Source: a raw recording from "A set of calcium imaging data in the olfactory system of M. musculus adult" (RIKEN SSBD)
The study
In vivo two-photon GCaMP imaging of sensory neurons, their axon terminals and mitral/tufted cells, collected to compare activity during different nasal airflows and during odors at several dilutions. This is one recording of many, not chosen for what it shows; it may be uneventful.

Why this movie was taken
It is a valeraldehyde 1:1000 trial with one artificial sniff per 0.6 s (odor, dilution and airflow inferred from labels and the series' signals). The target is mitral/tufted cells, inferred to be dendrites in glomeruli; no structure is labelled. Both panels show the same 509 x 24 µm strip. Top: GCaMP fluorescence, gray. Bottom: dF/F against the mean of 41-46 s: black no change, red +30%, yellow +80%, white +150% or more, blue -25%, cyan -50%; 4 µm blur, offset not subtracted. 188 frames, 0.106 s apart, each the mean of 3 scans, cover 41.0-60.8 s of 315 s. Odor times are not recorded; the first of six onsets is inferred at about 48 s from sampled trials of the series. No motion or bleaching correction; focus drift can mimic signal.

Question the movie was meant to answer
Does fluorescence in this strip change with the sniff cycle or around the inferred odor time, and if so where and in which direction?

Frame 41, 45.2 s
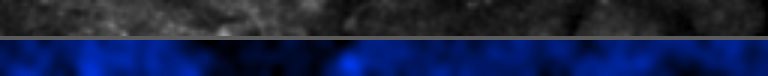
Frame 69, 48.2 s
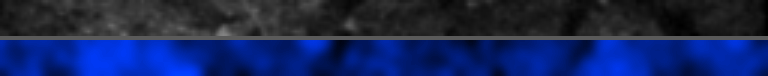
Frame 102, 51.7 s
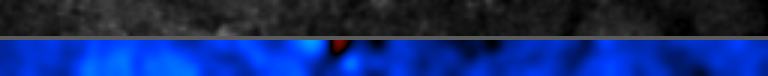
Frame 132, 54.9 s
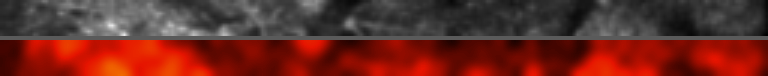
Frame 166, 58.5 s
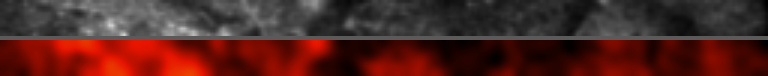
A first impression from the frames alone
Undershoot depth does not scale with the preceding excitation and is nearly its inverse between regions. Seen: tissue just past the middle has the largest rise (past the 150% display ceiling) but only a shallow undershoot at 51.2 s. The near end rises to about 120% and falls almost 40% below the mean. The patch short of the middle rises only 40-70% yet also drops clearly below the mean. Known: an after-hyperpolarization set by a cell's own firing should usually be larger after stronger firing. Inference: the undershoot is better explained by inhibition spreading from strongly driven tissue to its neighbors, or by loss of tonic drive that differs by region, than by cell-autonomous after-hyperpolarization alone. A slow indicator tail in the most excited tissue could mask its undershoot, and the unsubtracted offset distorts dF/F.

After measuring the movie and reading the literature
Post-odor dip grows with excitation, except one glomerulus
After a brief odor, five of the six imaged stretches of tissue dip below resting brightness more deeply the more they were excited, in two of two recordings; the one most strongly excited glomerulus dips little, but in the one recording where it could be tested it also failed to answer the next sniff, so its shallow dip does not show weak suppression.

What could not be tested comes first: five of six presentations, other dilutions, inhibition block and input imaging were unavailable. What follows is one field, two recordings, one presentation each.

After the odor, mitral/tufted fluorescence falls below its pre-odor mean for about 1.5 s. The first reader saw the strongest responder dip least. With unclipped, calibrated fluorescence the comparison holds: the middle glomerulus rises about 230% and dips 13-15%, the near end 125% and 36%, the patch 65% and 26%, and the shallow middle repeats under continuous airflow.

The general rule does not. Across 31 tiles the correlation is weak and non-significant. In 5 of 6 structures, depth increases with rise: rho 0.79 and 0.91 in the two recordings, surviving removal of any one of them. Only the middle breaks the pattern. Shared blur and neuropil mean six structures at most, and within single structures the relation is negative in two of five in the main movie.

Is the middle lightly suppressed? In the sniffed trial, at 51.5 s it returned 15-21% of its usual sniff response in 9 of 9 interior tiles within 0.14-0.36, against 72-91% in other regions; tail correction leaves this unchanged. At the preceding sniff, all regions but the patch were equally silent. So its shallow dip is no evidence of weak suppression. This is one sniff in one trial; under continuous flow its baseline did not recover late.

Could the display or the indicator create the exception? Offset cannot. A tail can in part: the signal's own fastest falls bound decay near 0.2-0.3 s, and correcting with 0.3 s brings the middle level with the patch and gap in the main movie, though it remains shallowest under continuous flow. Its excess is a plateau rather than an exponential, and its dip remains far smaller than the others' scaling predicts.

Part of the dip is missing sniff activity: depth follows sniff modulation (rho 0.85), and in the main movie neither the middle nor the patch falls below its ordinary sniff trough. The first reader's 'loss of tonic drive' is therefore partly supported; spread of inhibition to neighbors is not required by these data and not excluded.

The cause is untested. The nearest paper opened, PMC11908152, shows suppression growing with excitation across glomeruli; PMC8059884 ties calcium suppression to reduced input; PMC4463813 reports longer rather than deeper after-hyperpolarization with faster firing. The source paper could not be read. The next check is the other five presentations: does the same glomerulus miss the same sniff again, and longer at higher odor?

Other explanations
1. Lateral inhibition from the strongly driven glomerulus to neighbors (first reader). For: neighbors dip more than it does, and the 31-tile ranking is weakly negative. Against: in the other 5 structures depth rises with each region's own rise (2 of 2 recordings), and the adjacent patch keeps the most sniff response at 50.88 s (0.44). A broad inhibition scaled by local gain is not excluded. About 0.2 as main cause.

2. Regional loss of tonic or sniff drive alone (first reader's second suggestion). For: rho 0.85; deeper dips in the periodic movie; middle and patch never pass below their sniff trough in main. Against: five other ROIs do, and dips remain under continuous flow. It also under-predicts the middle's shallowness (17% expected, 8% seen). About 0.2 alone; likely a component.

3. Indicator tail. Strong for main (tau 0.3 s levels the middle with patch and gap), insufficient for continuous flow. About 0.2 as sole cause of the exception. Offset: rejected, ranks unchanged over its whole allowed range.

4. Sniff response lost in the middle because the tail hides it. Tested: ratio unchanged with tail correction of 0.2-0.4 s. Signal there is near baseline, so saturation is not the cause.

5. Axial focus shift: cannot be measured; the repeat in the second movie and glomerular borders argue against. Below 0.05.

6. Neuropil or out-of-focus light: the dark gap copies its neighbors' waveform, so the independent count is at most 6 structures. It could inflate the positive correlation.

7. Pump pause: rejected, the patch responds at 50.88 s and phase is kept.

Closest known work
Nearest opened: PMC11908152 (passages). In mitral/tufted glomeruli of awake mice, suppression of suppressed glomeruli grows with excitation of excited ones (18 of 27 preparation-odor pairings). Same: suppression grows with excitation. Differs: different glomeruli, across concentrations, no post-odor dip in the same glomerulus in the passages read. Left as new: same-region scaling of the post-odor dip, and one glomerulus where shallow dip and lost sniff response coincide. It cites Economo 2016 as finding the amount of suppression poorly predicted by excitation; PMC6474342 would not open.

PMC8059884 (passages): mitral/tufted calcium suppression nearly always accompanies glutamate suppression, which favors an input-side cause. No rise-to-dip relation seen.

PMC4463813 (passages): rat mitral cells in slices; faster firing gives larger AHP area by longer duration, while amplitude falls in the older group. Resembles 'longer, not deeper'; not odor-driven.

PMC6597857 (passages): detecting GCaMP6f suppression depends on baseline activity; fits a floor in a dim glomerulus.

PMC3610170 (passages): sniff-triggered mitral/tufted imaging; no post-odor dip ranking seen.

PMC4585128, PMC8275716: opened for keywords, no match. Other hits: abstracts only.

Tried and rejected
- Offset from zero to its limit, absolute dF, unclipped signal: three-region ranking unchanged.
- Lateral drift: none. Axial drift: not testable.
- Averaging and excerpting: each frame is 3 scans (0.106 s), which blurs sniff peaks equally everywhere and cannot make one glomerulus lose a sniff. The excerpt shows only the first presentation, so adaptation over presentations is unseen. The baseline is a mean over sniff cycles, which by itself makes the main-movie dips look deeper in regions with strong sniff modulation.
- Tail correction, tau 0.2-0.9 s. At 0.3 s the middle joins the weaker dippers in main; at 0.9 s, beyond the 0.2-0.3 s bound, its two halves rank 1st and 3rd of 8 in main and it is no longer shallowest in continuous. My first report understated this.
- Leave-one-structure-out: positive scaling survives in all cases; the middle is the only structure whose removal changes the sign.
- Common-template subtraction: plateau, not exponential.
- Graded refractoriness outside the middle: at 51.48 s none (rho -0.07); at 50.88 s rho -0.76; at 52.08 s rho +0.57, the opposite direction.

